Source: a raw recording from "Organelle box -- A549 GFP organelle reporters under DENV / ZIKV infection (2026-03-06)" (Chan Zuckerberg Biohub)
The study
Live A549 human lung adenocarcinoma cells, each well carrying one GFP-tagged organelle marker (MAP4, TOMM70, VPS35, ATG101, ATP1B3 or PEX3), were imaged in 3D every 6 h on a spinning-disk confocal in two uninfected wells, a dengue-infected well and a Zika-infected well. The collection allows organelles and cell shape to be compared across these conditions.

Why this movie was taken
It is one of 9 fields of dengue well C6 with the PEX3 marker; fields of one well may overlap and are not independent replicates. Left panel: GFP-tagged PEX3, marking peroxisomes, as a maximum projection that may not span the cells' whole depth (gamma 0.7, fixed contrast; brightest parts can saturate). Right panel: label-free phase of the same field, one plane, reconstructed from brightfield. Scale 0.353 µm per pixel. There are only 4 frames, at 0, 6, 12 and 18 h after the first; filming began a few hours after virus was added, dose not given. No channel reports which cells are infected. Cells can move, divide or detach unseen between frames; bleaching, drift and focus are uncorrected. The field was not chosen for what it shows and may be uneventful.

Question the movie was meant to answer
Do the distribution and brightness of the peroxisome marker, and the number and shape of the cells, change over 18 h in a dengue-exposed well, and if so how?

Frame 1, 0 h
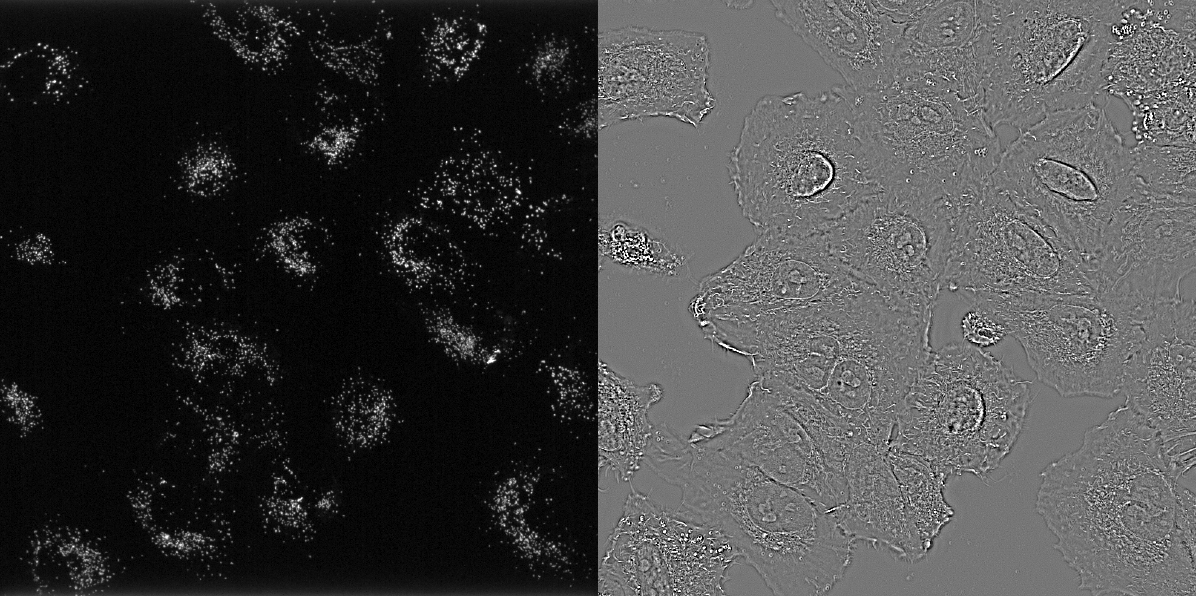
A549 cells are flat, adherent lung epithelial cells, and each carries many peroxisomes, small organelles that oxidise very-long-chain fatty acids, help make ether lipids and break down hydrogen peroxide. PEX3 sits in the peroxisomal membrane, where it docks the chaperone PEX19 as PEX19 delivers new membrane proteins, so GFP-PEX3 reports where peroxisomes are and roughly how many there are. Dengue replicates on remodelled ER, usually near the nucleus. In other work, peroxisomes also carry MAVS for antiviral signalling; dengue and Zika capsids bind PEX19, and capsid lowers peroxisome numbers, though that loss may not depend on the binding (PMC8874546). The experiment can therefore ask whether peroxisomes thin out, dim or regroup as exposure lengthens, and whether cells are lost.

For now the peroxisome population looks intact: PEX3 marks separate puncta with little diffuse signal between them. They crowd around nuclei, in several cells as a crescent on one side, probably because microtubules and their motors gather them near the centrosome, and they become sparse toward the thin cell margins. Density differs between neighbours, which need not reflect infection. Most cells are well spread in a loose sheet with gaps, their nuclei and nucleoli clear, while a few are compact and granular, perhaps stressed or dying; uninfected wells hold similar cells at this time. With virus already present for hours, this is not an uninfected baseline.

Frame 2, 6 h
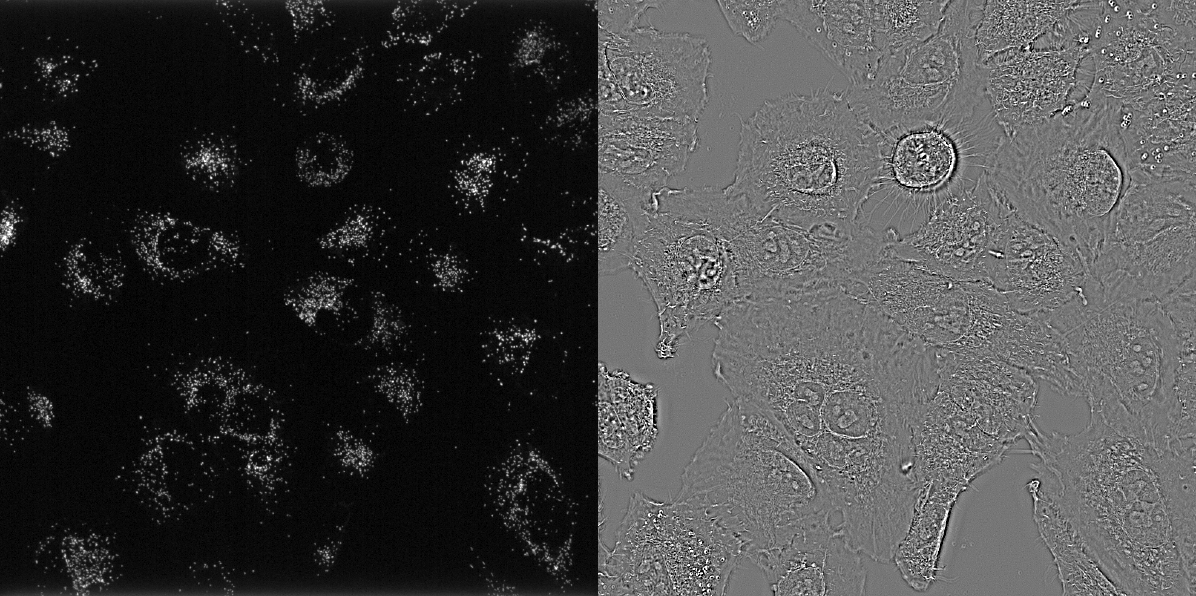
The cells are still cycling and moving, with no obvious loss of peroxisomes. One cell in the upper middle of the sheet has rounded up, almost certainly for mitosis: it is a smooth sphere still tied to the substrate by radiating retraction fibres, unlike a blebbing, dying cell. Its PEX3 puncta form a ring around an almost empty centre, probably because the spindle and chromosomes exclude organelles. The peroxisomes stay separate, so both daughters can inherit some.

Other cells appear to have divided unseen. Just below it, two smaller cells, each with its own PEX3 cluster, occupy the place of one large cell with a peroxisome crescent. To its upper right, two compact cells separated by a narrow cleft, both carrying scattered puncta, stand where one large cell with a dense cluster lay. Both pairs are probably daughters, the second perhaps still respreading, though migration could also explain them. Cells have closed some gaps, and others have drawn out into tails, as migrating cells do. One small compact granular body has gone, by detachment or movement; it carried no PEX3 cluster, so it may have been a cell remnant.

Puncta elsewhere remain discrete and perinuclear, at similar brightness, and their total in the field is within about 5% of the start, so a dengue-driven decline is not apparent yet.

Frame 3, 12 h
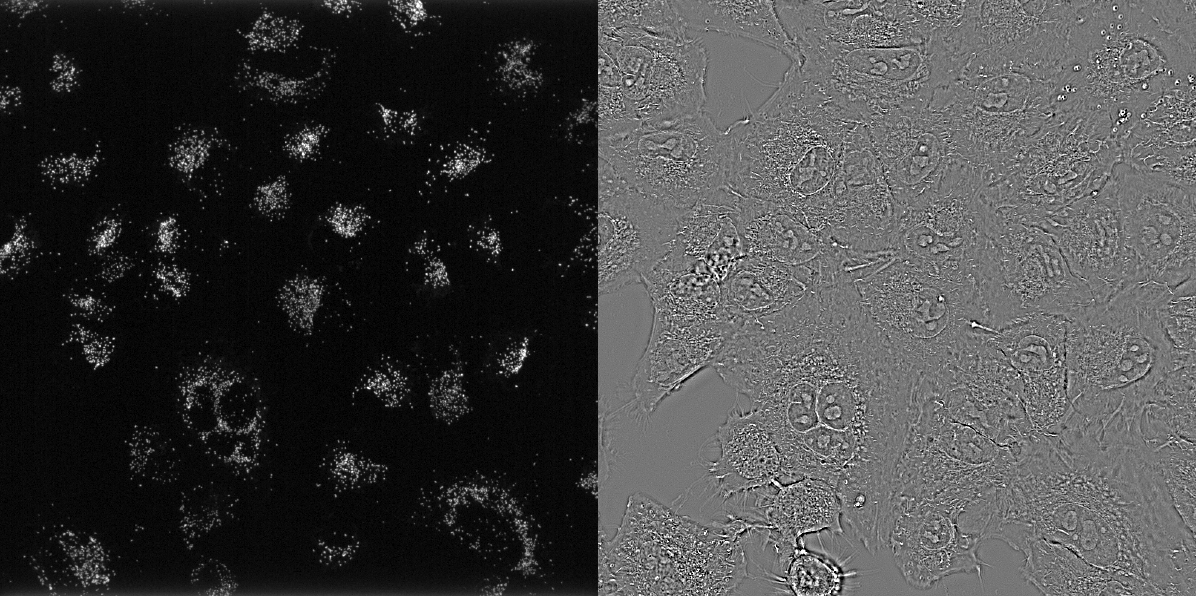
The sheet keeps proliferating, and the peroxisomes are being shared out among more, smaller cells. The rounded cell has gone, and two flat, nucleated cells now lie where it was, each with a compact PEX3 cluster. These are very likely its daughters, which supports the reading of mitosis, although the division itself fell between frames. On the left, two large cells with broad peroxisome arcs have given way to about six smaller clusters around several nuclei, probably through division plus some migration; coarse granular material overlies this group, perhaps a failing cell. Beside the lower-left gap, two contracted granular cells on retraction fibres replace one spread cell and are probably daughters that have not yet respread. Just below them a third cell has rounded up on fibres with a ring of puncta, as expected in mitosis.

A large cell with three closely packed nuclei persists, its peroxisomes wrapping around them. It may have arisen from failed cytokinesis or fusion, and need not reflect infection.

Spreading cells have closed gaps on the right, while one on the lower left has widened. Puncta stay discrete and similarly bright, so tighter clusters probably reflect smaller, crowded cells. The number of puncta in the whole field has not grown with the number of cells: it is slightly below the 0 h count. Each cell therefore holds fewer, either because division has outrun peroxisome multiplication or because peroxisomes are being lost; the frames cannot tell these apart.

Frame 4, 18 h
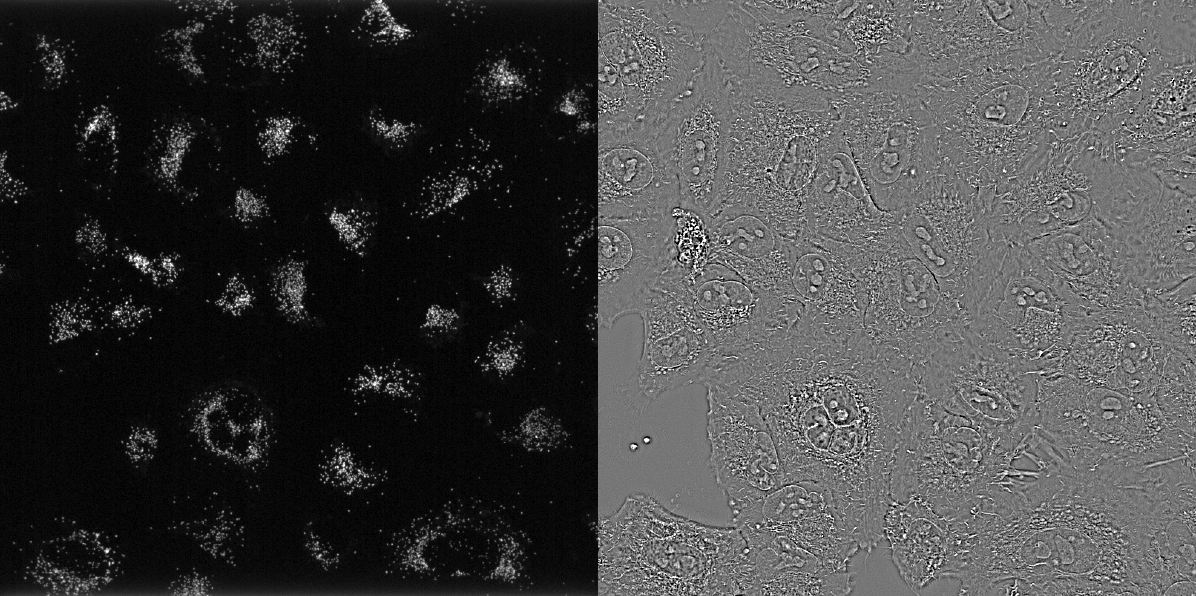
The epithelial sheet keeps spreading, but its peroxisome pool has not kept pace with its cells. Cells number roughly 40, against about 25 at the start, while the PEX3 puncta counted across the field are about 8% fewer and total PEX3 signal only about 9% higher. In four uninfected fields from two wells the same count rose by 27–44% over 18 h. Fewer peroxisomes per cell would fit dengue slowing peroxisome formation, but a difference between wells, or overlap of puncta in crowded clusters, could also contribute, and infected cells are unmarked. Individual puncta stay discrete and about as bright, so the shortfall is in number rather than marker brightness.

Cells have sealed the upper-left gap, and the two contracted cells beside the lower-left gap have flattened, with nuclei now clear, so they were probably not dying. The rounded cell near the bottom is gone; it probably divided and respread, but no daughter pair is clear enough to confirm this.

In the cell with three packed nuclei, peroxisomes have drawn in to within about 20 µm of the centre of the nuclear group, amid coarser granules, perhaps through stronger transport inward or early stress. In the large lower-right cell they have instead shifted from a one-sided arc to both flanks of the nucleus, so there is no common direction of change.

One compact granular body on the left, perhaps a dying cell, overlaps PEX3 puncta dimmer than its neighbours', possibly because it sits partly outside the projected depth. It lies near the coarse granules seen at 12 h, so its decline may have begun earlier.

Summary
Peroxisomes, marked by PEX3, carry out lipid and peroxide metabolism. They stay as separate puncta that gather around nuclei, probably through microtubule transport. At 0 h the loose sheet contains well-spread cells, several with one-sided peroxisome crescents. By 6 h one cell has rounded on retraction fibres, almost certainly in mitosis, with its peroxisomes in a ring. By 12 h two flat cells with compact PEX3 clusters lie in its place, and a second cell near the bottom has rounded; by 18 h that one has gone, probably respread after division. Other pairs of small cells at 6 and 12 h are probably daughters of unseen divisions. Division, migration and spreading fill most gaps, and from 12 h many cells are smaller with tighter clusters. Total peroxisome number stays nearly flat while cells multiply, so each cell holds fewer. One compact granular body at 18 h may be a dying cell.

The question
Between 0 and 18 h cells rise from roughly 25 to 40, become mostly smaller, and cell-free area falls from about 20% to 4%. PEX3 shifts from broad crescents toward compact perinuclear clusters in many cells. Individual puncta keep similar brightness, but their number in the field falls by about 8% and total PEX3 signal rises only about 9%. In four uninfected fields from two wells, puncta rose by 27–44% and signal by 27–47%; a second field of this dengue well resembled this one (puncta down about 10%, signal up about 20%). There is no cell loss or abrupt peroxisome collapse here, but peroxisome number lags behind proliferation more than in the uninfected fields. In other work, capsid expression lowers peroxisome numbers in A549 cells by impairing their formation (PMC8874546), which could produce such a lag. The movie does not show that dengue causes it: infected cells are unmarked, only one dengue well was filmed, uninfected fields also filled more free area, and crowding and projection depth can hide puncta.

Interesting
1. Mitotic cells hold peroxisomes in a ring around an empty centre (6 and 12 h). Spindle and chromosomes may exclude them, or the cortex may hold them, aiding even inheritance. In other cells, mitotic peroxisomes gather at the spindle poles (PMC6664238); no two-pole pattern is clear here, though the spindle axis is unknown. The ring is clear; the mechanism is a guess. Test with minute-scale 3D imaging plus a DNA and tubulin marker, counting peroxisomes per daughter.

2. In the multinucleate cell, peroxisomes outline a group of nuclei and tighten by 18 h to within about 20 µm of its centre, as coarse granules gather there. This could reflect a shared microtubule centre, early stress or infection. I am confident of the pattern, not the cause. Test with centrosome, lipid-droplet and lysosome stains, viral NS3 or dsRNA staining, and uninfected multinucleate cells.

3. Peroxisome number stays flat while cells multiply, unlike in the uninfected fields. Reduced formation, increased degradation or a slower-multiplying well could explain it. The flat count held at every detection threshold tried; the cause is open. Test with per-cell 3D counts in replicate wells, dsRNA staining to separate infected from uninfected neighbours, and a pexophagy reporter.

